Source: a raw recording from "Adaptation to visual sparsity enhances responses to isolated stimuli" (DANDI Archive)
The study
The authors image genetically targeted neurons of the motion-vision pathways in the optic lobe of living, head-fixed flies by two-photon microscopy while the fly views light and dark patterns. They ask whether and how these neurons adapt to stimulus sparsity, that is, whether contrast changes are rare and isolated or dense.

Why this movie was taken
It is one of many recordings, made across ON- and OFF-pathway cell types; nobody chose it for what it shows. L3 lamina neurons, postsynaptic to photoreceptors, express GCaMP6f (brighter = more calcium) in a female 2-7 days old (listed genotype +;UASGC6f_+;0595_+). One optical plane, 930 nm excitation. Top: fluorescence. Bottom: difference from each pixel's clip median (grey none, white brighter, black dimmer). The clip is one minute, starting 6.7 min into a 15 min recording; 195 frames, each averaging 4 raw frames, about 0.31 s apart at the stated 13 frames/s (the file also carries a conflicting rate of 3). Averaging and smoothing hide fast or fine changes. Background was subtracted; remaining motion and bleaching were not corrected for this clip. Stimulus identity and times, and scale, are not recorded. Paired black and white edges may be tissue motion; faint stripes may be stray stimulus light.

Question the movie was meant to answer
Does calcium in the L3 neurons change during visual stimulation, and if so where, when and in which direction?

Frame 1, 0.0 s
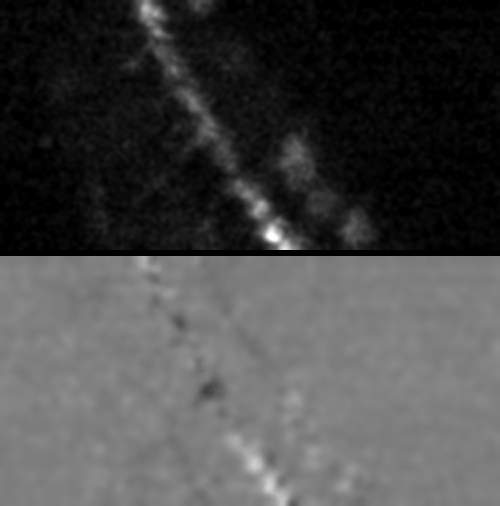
L3 neurons carry luminance information from the lamina into the medulla. Photoreceptors R1–R6 release histamine onto their dendrites, opening chloride channels, so light hyperpolarizes L3 and darkness depolarizes it. In other work, calcium in L3 terminals falls in light, rises in dark and stays comparatively sustained, and L3 supplies medulla neurons such as Tm9 and Mi9, upstream of motion-detecting T5 and T4. With one L3 per visual column, neighbouring terminals report neighbouring points in space. The experiment probes whether such signals depend on how sparse or dense the contrast changes are.

The continuous beaded band is probably the row of L3 terminals in medulla layer M3, cut across many columns. The dimmer, rounded structures alongside could be labelled cell bodies or out-of-plane processes; this plane alone cannot settle it.

GCaMP6f reports uneven calcium along the row. Terminals toward one end sit above their clip median, while a small group midway sits below theirs, which could mean columns seeing different luminance. However, the bright stretch has a thin dark flank, so a slight tissue shift may contribute. Raw brightness also reflects expression and focus, and with stimulus timing unknown, one frame cannot show a response.

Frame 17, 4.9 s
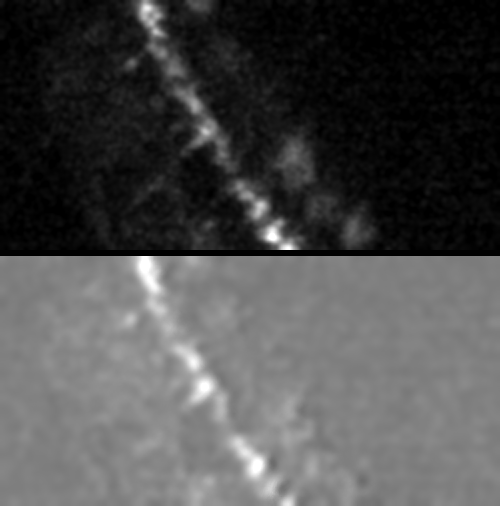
The L3 terminals swing together several times in these five seconds. GCaMP6f rises along the whole row at 0.3-0.6 s, by about a fifth to a third over the median, collapses by 0.9 s, and is low at 1.5-1.8 s. It is near median by 2.5 s, low again at 3.4 s, near or slightly below median from 3.7 to 4.6 s, and then jumps 24-36% above median now, within one 0.3 s step. Both dips are strongest from the upper end to mid-row and weaker at the lower end, whereas both rises span the row.

Such shared changes fit luminance steps seen by many columns. Light would close calcium channels in the terminals by hyperpolarizing L3, and darkness would reopen them, but without stimulus times this is inference. The mid-row terminal with a side spur falls most, to about half its median in each dip, so its low signal at the start was probably part of this modulation.

The present rise mostly lacks paired dark edges, arguing against purely sideways movement. However, the spur and faint neighbouring processes also stand out more, so a small focus shift may contribute. The rounded structures change much less, and do not share the dips.

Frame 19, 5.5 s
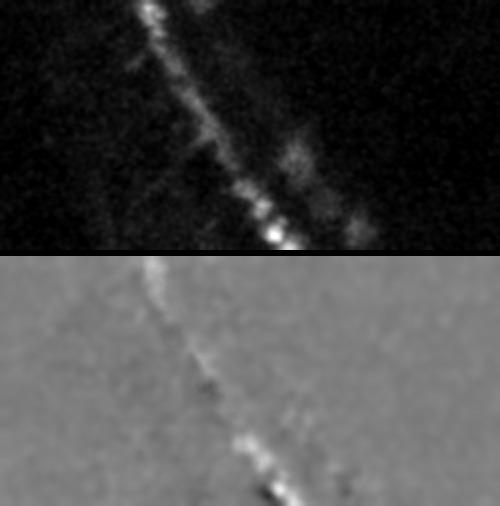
The L3 terminals are losing the calcium they had just gained. The middle of the row falls fastest: the terminal with the side spur drops from far above its median to near it within about 0.3 s, then slightly below. Terminals at the upper end fall more gradually, while those in the lower part stay clearly elevated.

A likely cause is renewed light on the mid-row columns, with hyperpolarization closing calcium channels while pumps and exchangers clear the terminals. A decay over a few tenths of a second is plausible for GCaMP6f. The elevation was therefore brief in mid-row, which need not contradict L3's sustained signalling if the dark period was short. The uneven decline could reflect different luminance histories between columns.

Movement still confounds this: the lowest terminals now have a dark flank, suggesting a sideways shift, and the spur and faint processes fade together, so focus may contribute. The rounded structures remain comparatively steady.

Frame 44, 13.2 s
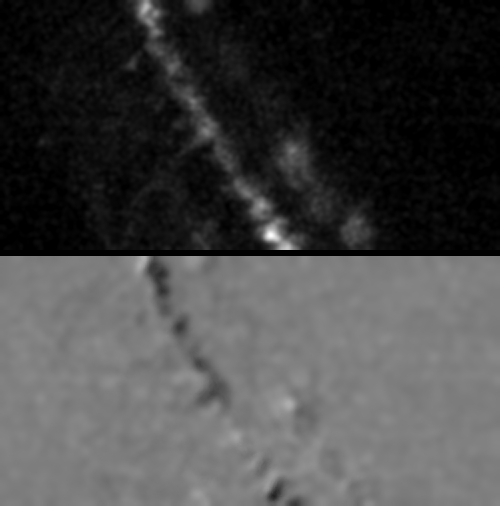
The L3 terminals move from raised to lowered calcium for more than three seconds, recover, and then slip part of the way down again. GCaMP6f is near median along most of the row by 6.8 s, with only the upper end and part of the lower row still raised. The terminal with the side spur falls by over a third at 7.7 s, eases at 8.9 s, and is dimmest at 10.8-11.1 s, at about half its median, when the whole row is down. By 11.7 s the row is back near or above median, and the upper and middle row now sits some 15-20% low again.

Maintained or repeated light on these columns would keep L3 hyperpolarized and its calcium channels mostly closed, fitting L3's known sustained luminance signalling. Without stimulus times this remains a guess, and slow focus drift could also lower the signal, since the spur and its faint process dim too.

Sideways movement also matters: at 12.0 and 13.2 s the upper terminals and rounded structures carry paired bright and dark edges, so the present upper-row dip is not a clear calcium event. The low at 10.8-11.1 s outlasts the sideways shift, which has gone by 11.1 s while the row stays dim, making it the stronger candidate.

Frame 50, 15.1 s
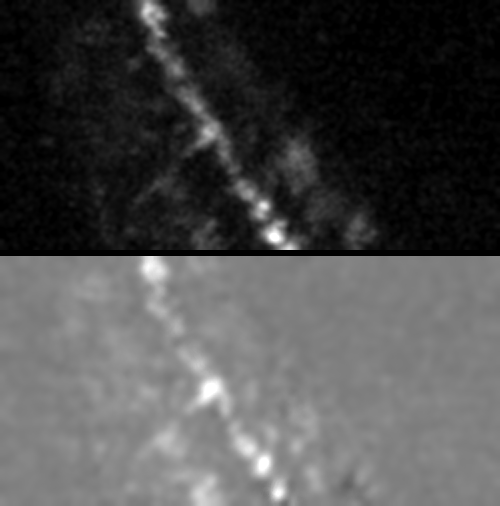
The L3 terminals climb out of their low-calcium state in two stages: a slow, uneven recovery, then a sharp shared rise. GCaMP6f recovers first around mid-row, slightly above median by 13.8-14.2 s while upper terminals lag, and most of the row is near median at 14.5 s. Between 14.8 and 15.1 s nearly every terminal brightens, most strongly the one with the side spur.

Darkening across many columns could do this: less histamine from photoreceptors would let L3 depolarize and calcium enter its terminals. The event resembles the rise at 4.9 s, about 10 s earlier, but two events cannot establish a stimulus rhythm.

The upper terminals' paired edges at 14.8 s indicate a sideways shift, whereas the final rise is mostly unpaired. However, the spur, faint processes and haze on that side brighten too, so a focus change remains a serious alternative. The rounded structures change weakly and unevenly.

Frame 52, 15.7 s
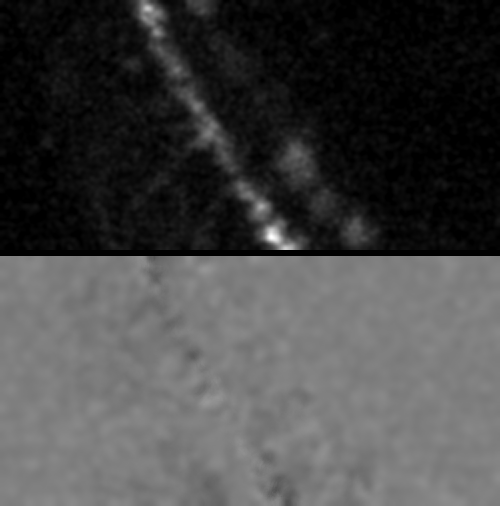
The L3 terminals return to baseline almost as fast as they rose, so their shared calcium elevation, if real, lasted well under a second. GCaMP6f falls along the whole row by 15.4 s, though most terminals remain modestly raised, and reaches about median by 15.7 s, slightly below it at the upper and lowest ends. Unlike the decline at 5.5 s, no lower group stays elevated.

Light returning after a brief dark period could hyperpolarize L3, close its calcium channels and let the terminals clear calcium; that speed is plausible for GCaMP6f. A prolonged dark step fits less well, because L3 typically holds its signal.

The diffuse signal and patches on the spur side have largely gone by 15.4 s, before the row settles, and the spur then fades too. A brief focus excursion could do this, but so could calcium falling faster in those labelled processes than in the row: in two other flies recorded in the same way, the diffuse signal also brightens with the row and tends to run slightly ahead of it. The rounded structures keep their pattern throughout, which favours little change of depth, though some tissue shift persists at the lowest terminals.

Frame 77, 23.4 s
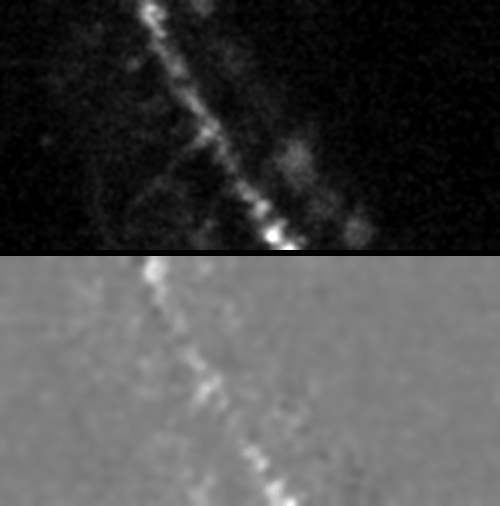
The L3 terminals pass through two calcium lows, the second long and about as deep as the one at 11 s, then climb into repeated rises. At 16.3 s the diffuse processes beside the row and the spur terminal brighten while most of the row stays at median. GCaMP6f then dips at 17.2 s, most in the spur terminal, recovers at 18.2 s, and is far below median along nearly the whole row from about 19.4 to 20.3 s, with the spur terminal reaching about half its median. The row jumps above median at 21.5 s, dips briefly at 22.2 s, and is raised again at 22.5 s and now.

Light on many columns could hyperpolarize L3 and shut calcium entry, with later darkening reversing this. The plateau of about a second is what a maintained light step would give, but stimulus times are missing.

The upper terminals' bright flank marks a sideways shift that begins and ends with the long low, so movement may shape it, although the whole width of the row dims. The rounded structures change by only about a tenth, arguing against a general loss of excitation. The diffuse signal falls and returns with the row, so either those processes share the modulation or focus changes a little.

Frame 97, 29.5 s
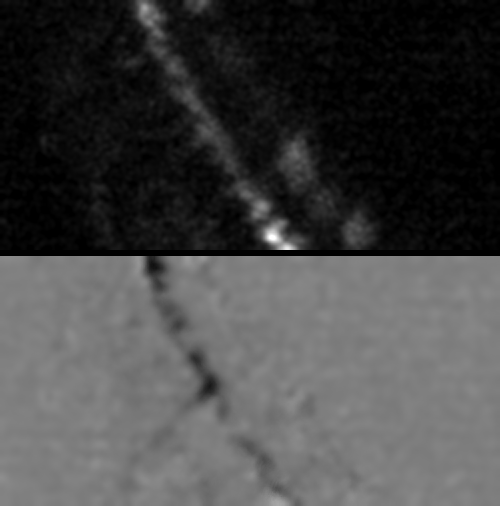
The L3 terminals mostly hold raised calcium for about five seconds, then drop together into a brief low, shallower than the one near 20 s. Mid-row interrupts this first: at 24.0-24.3 s the terminal with the side spur and its upper neighbours dim by up to a quarter while the lower end stays at or above median. By 24.9-25.2 s they are bright again, and the spur terminal peaks repeatedly, at 25.2, 26.5 and 28.0 s, some 35-40% above its median. A dip centred on a few columns fits L3's column-by-column input, perhaps a light feature crossing that patch of visual space, though the diffuse processes beside the row dim with it.

The final fall, between 28.9 and 29.5 s, takes in nearly the whole row, least at its lowest end, consistent with light hyperpolarizing L3 across many columns. Deep lows at 11, 20 and now 29.5 s hint at recurrence every 9-10 s, but the extra low at 17 s does not fit and stimulus times are unknown.

This low largely lacks bright flanks, unlike the sideways shift at 27.1-27.4 s, and the rounded structures stay comparatively steady. The spur's thin process fades too, so either it shares the calcium change or focus has shifted.

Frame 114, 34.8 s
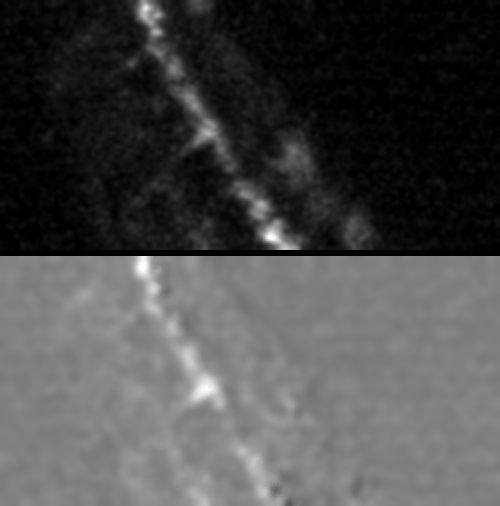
The L3 terminals leave their low-calcium state within one 0.3 s step, then go through a mixed phase of mid-row events before another strong shared rise. GCaMP6f is near median at 29.8 s, when the diffuse processes beside the row are already bright, and modestly raised in the upper row at 30.2-30.5 s. The upper-middle row and spur terminal dip together at 30.8 s. From 31.4 to 32.0 s the spur terminal is 10-25% raised while the rest of the row stays near median, without a matching dark edge. That suggests a column-specific calcium signal, perhaps a dark feature in its patch of visual space. Its upper neighbours join at 32.3 s, the row is slightly low at 32.9 s, and the spur terminal leads again at 33.5 s.

Nearly the whole row is raised now, as expected if darkening depolarizes L3 across many columns. The rise is largest in the spur terminal, at nearly 40%, and about 10-20% elsewhere.

Paired edges at 33.8 s show a sideways shift, still present at the row's ends. Diffuse signal and processes on the spur side brighten with the peak too, so a small focus change may contribute, although the rounded structures alter by only about 5%.

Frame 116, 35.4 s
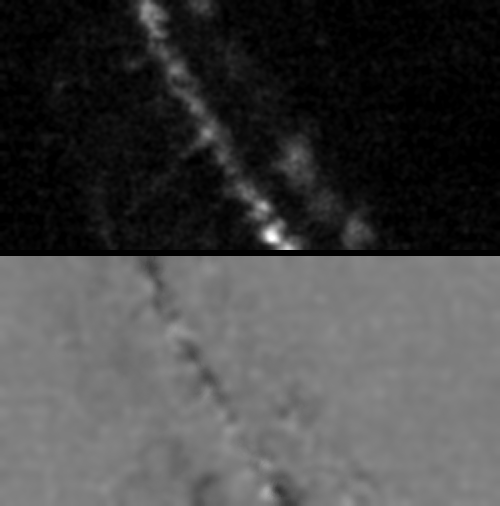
The L3 terminals lose their shared calcium elevation within about 0.6 s, and the upper and middle row end slightly below median. Most of the fall occurs by 35.1 s, when the terminal with the side spur and its thin process remain modestly raised; by 35.4 s that terminal is low too. The dip is much shallower than those near 20 and 29.5 s.

Renewed light could hyperpolarize L3, stopping calcium entry while the terminals clear what remains. However, the largest drop, within one 0.31 s step, is fast even for GCaMP6f, and the diffuse signal on the spur side falls further, from about 40% above to below its median in the same step. A brief focus shift or tissue movement is therefore a real alternative for part of this peak. Against a large change of depth, the rounded structures keep nearly the same pattern and brightness; one of them looks briefly ring-like at 35.1 s, but that is within what noise could give. Paired edges at the lowest terminals show sideways movement, so no calcium change can be read there.

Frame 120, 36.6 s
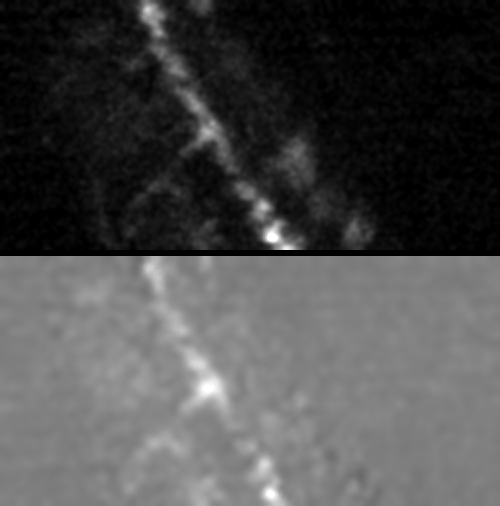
The L3 terminals sink further into low calcium, then swing to a strong rise that does not start everywhere at once. GCaMP6f falls along nearly the whole row through 36.0 s, so the shallow dip at 35.4 s was the start of a deeper low. By 36.3 s the terminal with the side spur has jumped well above median and the lowest terminals are raised, while upper terminals remain low; these follow by 36.6 s.

Light followed by darkening could produce this, with L3 hyperpolarizing and then readmitting calcium. The staggered onset might reflect a dark edge crossing neighbouring columns, or columns differing in gain.

However, the spur's thin process and surrounding haze appear at 36.3 s with the mid-row jump. Tilting or focus movement could therefore mimic the stagger, although the rounded structures change little. This peak comes only about 1.8 s after the last, weakening the suggested 10 s recurrence.

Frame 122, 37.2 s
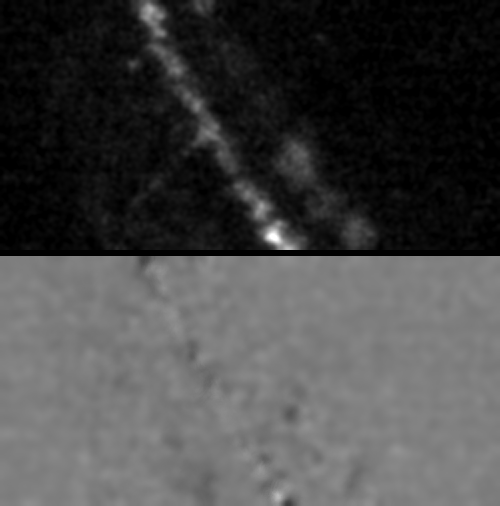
The L3 terminals give back their shared calcium rise within about 0.6 s, leaving GCaMP6f near median along the row. The terminal with the side spur, which led the rise at 36.3 s, loses more than half of its excess by 36.9 s, while the rest of the row loses about a quarter. It only comes down to the level of its upper neighbours, still some 20% raised, and by 37.2 s all have settled together.

Renewed light on many columns could hyperpolarize L3 and stop calcium entry in this way. The spur terminal's steeper early fall might mean that its column was relit first, as when a dark feature sweeps across neighbouring columns, but because it never drops below its neighbours the order is weak evidence.

The diffuse signal and the spur's thin process fade ahead of the row, as after 15.1 s. Either calcium clears faster in those processes or a small focus change inflated the 36.6 s peak; the steady rounded structures give no sign of a large one. The row elevation that outlasts them is the better candidate for calcium. At 37.2 s, paired edges at both ends of the row show a sideways shift, so the small residual differences there are not evidence of signalling.

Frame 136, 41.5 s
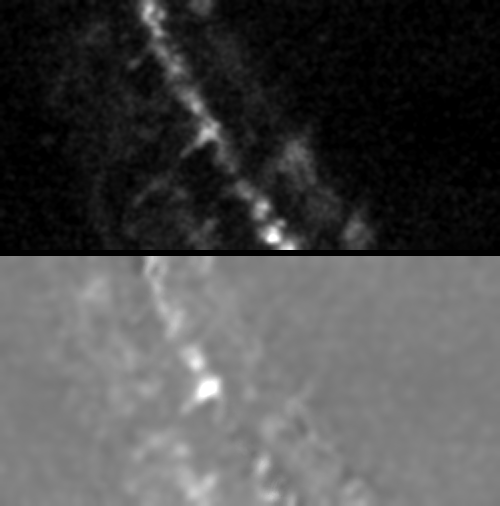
The L3 terminals wander slightly below baseline for two and a half seconds, dip together, then rise twice in the middle and upper row. GCaMP6f falls by 10-20% in the upper and middle row at 37.5 s, and the spur terminal rises briefly by a fifth at 39.1 s. Nearly the whole row is 15-25% low at 40.0-40.3 s. By 40.9 s the terminal with the side spur is about half again above its median and its upper neighbours are raised; this eases at 41.2 s and returns now, while the lower row is hardly raised.

Light then darkness could hyperpolarize and depolarize L3 in this way, with the regional rise reflecting darker columns there. The low adds to those near 11, 20 and 29.5 s, though the extra low at 36.0 s keeps any rhythm uncertain.

A sideways shift accompanies the 40.3 s low, so part of it may be movement. Several processes and patches on the spur side emerge with the present peak, about 70% above their median, and were already a third up at 40.9 s. They may share the calcium rise, or focus may add to it. The rounded structures keep their outline and brighten by 15% or less, and the spur terminal is equally bright in both peaks although the haze is not, so its rise is the better calcium candidate.

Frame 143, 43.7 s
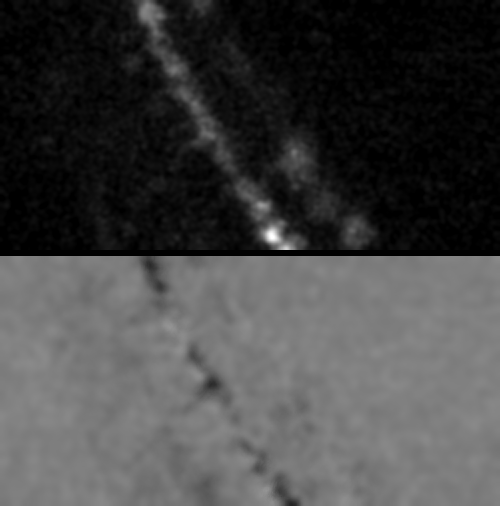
The upper and middle L3 terminals now lose their calcium over about a second, more slowly than after the earlier peaks. GCaMP6f in the terminal with the side spur is still over 40% raised at 41.8 s and about 30% at 42.2-42.5 s. It drops to baseline at 42.8 s, rebounds briefly to about 20% at 43.1 s, and is near median by 43.4 s. By 43.7 s that terminal and the upper end are about a fifth low, and the rest of the row slightly so.

An elevation lasting over a second fits L3's sustained response to darkness better than the sub-second peaks did. The decline could reflect gradual or flickering relighting; adaptation is less likely, because L3 calcium shows little of it in other work (PMC8967382). The final drop might mark stronger light and hyperpolarization.

The haze and patches on the spur side follow the terminals, including the gap at 42.8 s and the rebound at 43.1 s, so they either share the calcium change or reflect a small change of focus. Paired edges in the lower row through much of the interval reveal sideways movement. The spur terminal's persistent elevation is therefore the clearest calcium candidate.

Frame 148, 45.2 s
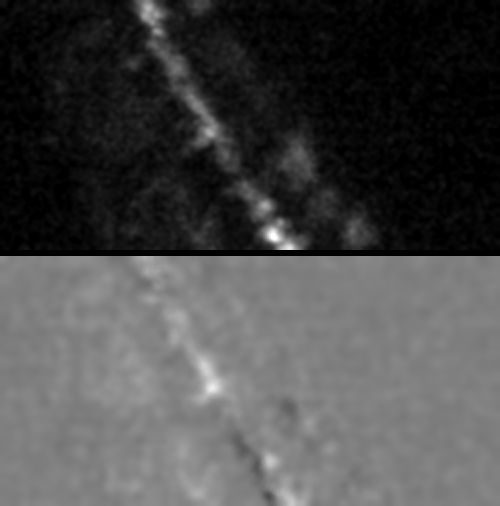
The L3 terminals complete their fall into low calcium, recover only partly, then rise abruptly in the upper and middle row. GCaMP6f is lowest at 44.0 s, along most of the row and including the spur's thin process. It is back near median by 44.3 s, but the terminal with the side spur and part of the lower row stay slightly low through 44.6 s. Between 44.9 and 45.2 s, that terminal and those above it move well above median.

Brief bright light, weaker illumination and then darkening could hyperpolarize L3 in steps and then depolarize it. This low comes only about 4 s after the one at 40.0 s, further weakening the idea of a 10 s rhythm.

Paired edges along the row at 44.9 s show a sideways shift, still present in the lower row at 45.2 s, so nothing can be read there. The spur terminal's rise is mostly unpaired, but haze and patches return on that side with it, so refocusing may have enlarged it.

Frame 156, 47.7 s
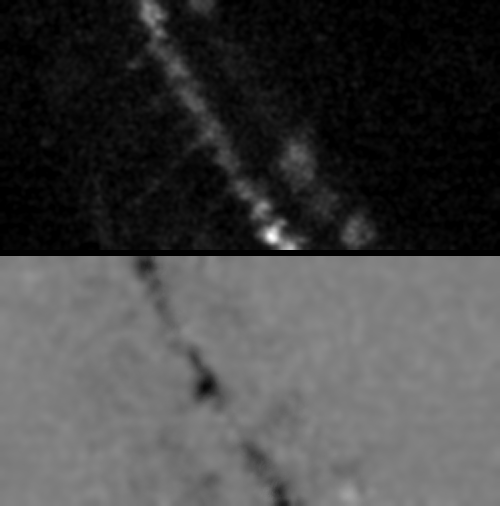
The upper and middle L3 terminals drop back to baseline, hold a calcium-like rise for about a second, then fall into another shared low. GCaMP6f is near median by 45.5 s, raised by 15-40% in the upper and middle row from 45.8 to 46.8 s, with the lower row hardly involved, and near median again at 47.1 s. By 47.4 s mid-row is low, and by 47.7 s most of the row is, deepest in the terminal with the side spur, nearly 40% down.

Darkening followed by light could depolarize and then hyperpolarize L3 this way, the plateau matching a dark period of about a second. Curved patches and haze accompany the raised state and fade in the low one, leaving a thin straight process from the spur. The straight process is visible in the raised state too, beside the curved one, so the two states need not be different depths: processes whose own calcium rises would look the same. A small change of focus could add to it, but the rounded structures keep their pattern and dim by only about a tenth in the low. Paired edges from 45.5 to 46.5 s add sideways movement, which has ended by the time of the low.

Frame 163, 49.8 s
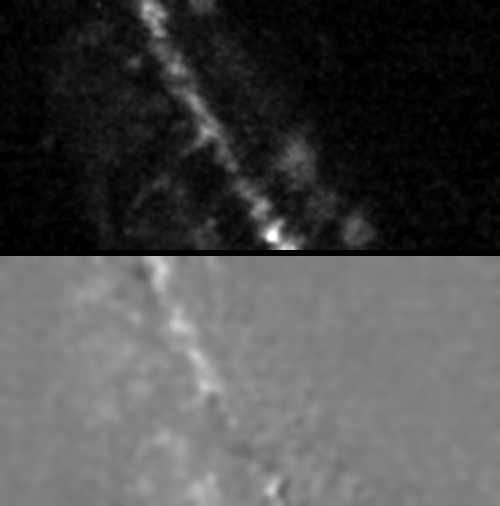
The L3 terminals leave the low state within about 0.3 s, and the row then splits: the upper-middle terminals wax and wane above median while the lower ones stay near or below it. GCaMP6f is raised by 10-20% from the upper-middle row to the terminal with the side spur at 48.0-48.3 s. The spur terminal returns to median by 48.6 s, when its upper neighbours are still 15% up; these too are at median at 48.9 s, raised again at 49.5 s, and both are about 20% raised now.

Darker upper-middle columns could depolarize their L3 cells and open calcium channels while lower columns see more light, fitting L3's column-by-column signalling. The interruptions suggest repeated changes rather than one sustained state. Stimulus content is unknown, so this is a guess.

The upper-middle elevation at 48.6 and 49.5 s is the better calcium candidate, because haze on the spur side is weak then and dark flanks are slight. At 49.2 s the upper row's dark flank shows a sideways shift. By 49.8 s haze and curved patches have returned, either as part of the same rise or through a small change of focus, while the rounded structures stay within 5%; the lowest terminals' paired edges show movement.

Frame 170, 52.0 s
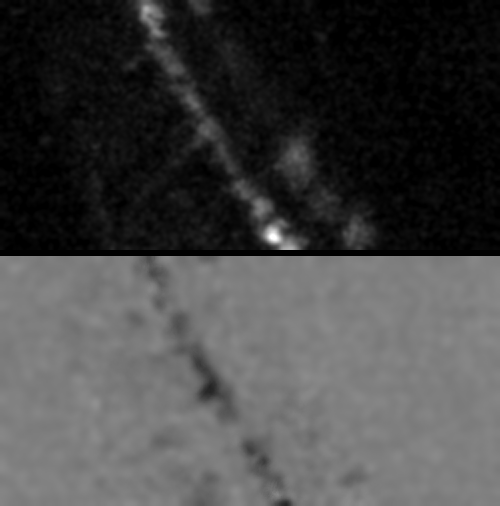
The upper and middle L3 terminals hold raised calcium for about another second, return to near median by 51.1 s, then drop abruptly into a shared low. GCaMP6f is 10-20% raised in the upper-middle row through 50.8 s. The fall from 51.7 to 52.0 s takes in nearly the whole row, by about 10% at its ends and about 30% around the terminal with the side spur.

Light reaching many columns could produce the final step by hyperpolarizing L3 and stopping calcium entry. The recent lows, at 36.0, 40.0, 44.0, 47.7 and now 52.0 s, lie about 4 s apart. That could be a repeating stimulus or chance, because what happens between them is irregular and no 4 s rhythm stands out in the signal as a whole.

The upper-row elevation persists at 50.2-50.5 s when the haze is weak, so it does not depend on the haze. Paired edges from 51.1 to 51.7 s mainly show sideways shifts. The low at 52.0 s lacks bright flanks and the rounded structures change little. The spur-side patches have faded with the row, so a change of depth cannot be ruled out.

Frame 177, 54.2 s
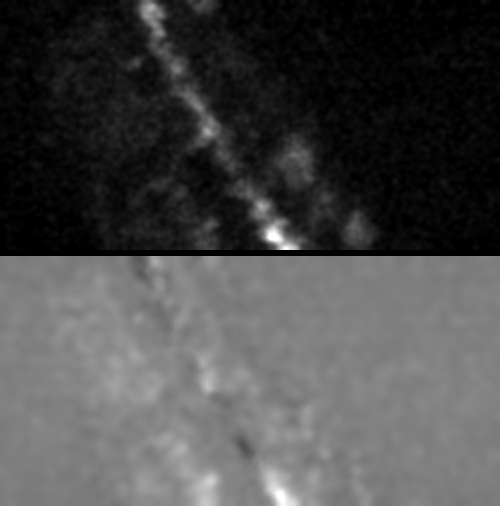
The L3 terminals deepen their shared low by 52.3 s and hold it through 53.8 s, then return to near or above median within one 0.3 s step. GCaMP6f falls by about half in the terminal with the side spur, by about 40% in its upper neighbours, by 30-40% at the upper end, and by 10-30% in the lower row. This is the deepest low yet, and it keeps nearly the same pattern for about 1.5 s.

A maintained plateau is what sustained light would produce: steady histamine release would keep L3 hyperpolarized, with little calcium entering its terminals. The upper and mid row lack bright flanks, no sideways shift lasts through the low, and the rounded structures dim by only about a tenth, so movement explains little, although a stable change of depth could also hold the row dim.

The abrupt end, back to median across the row, fits light being removed and calcium channels reopening, with the spur and lowest terminals going 10-15% above median. Haze and patches on the spur side overshoot more than the row, by more than half. In other L3 recordings such diffuse signal also rises with the row and tends to run ahead of it, so this need not be refocusing, and the rounded structures barely change at the step. Paired edges at the upper end still show some sideways shift.

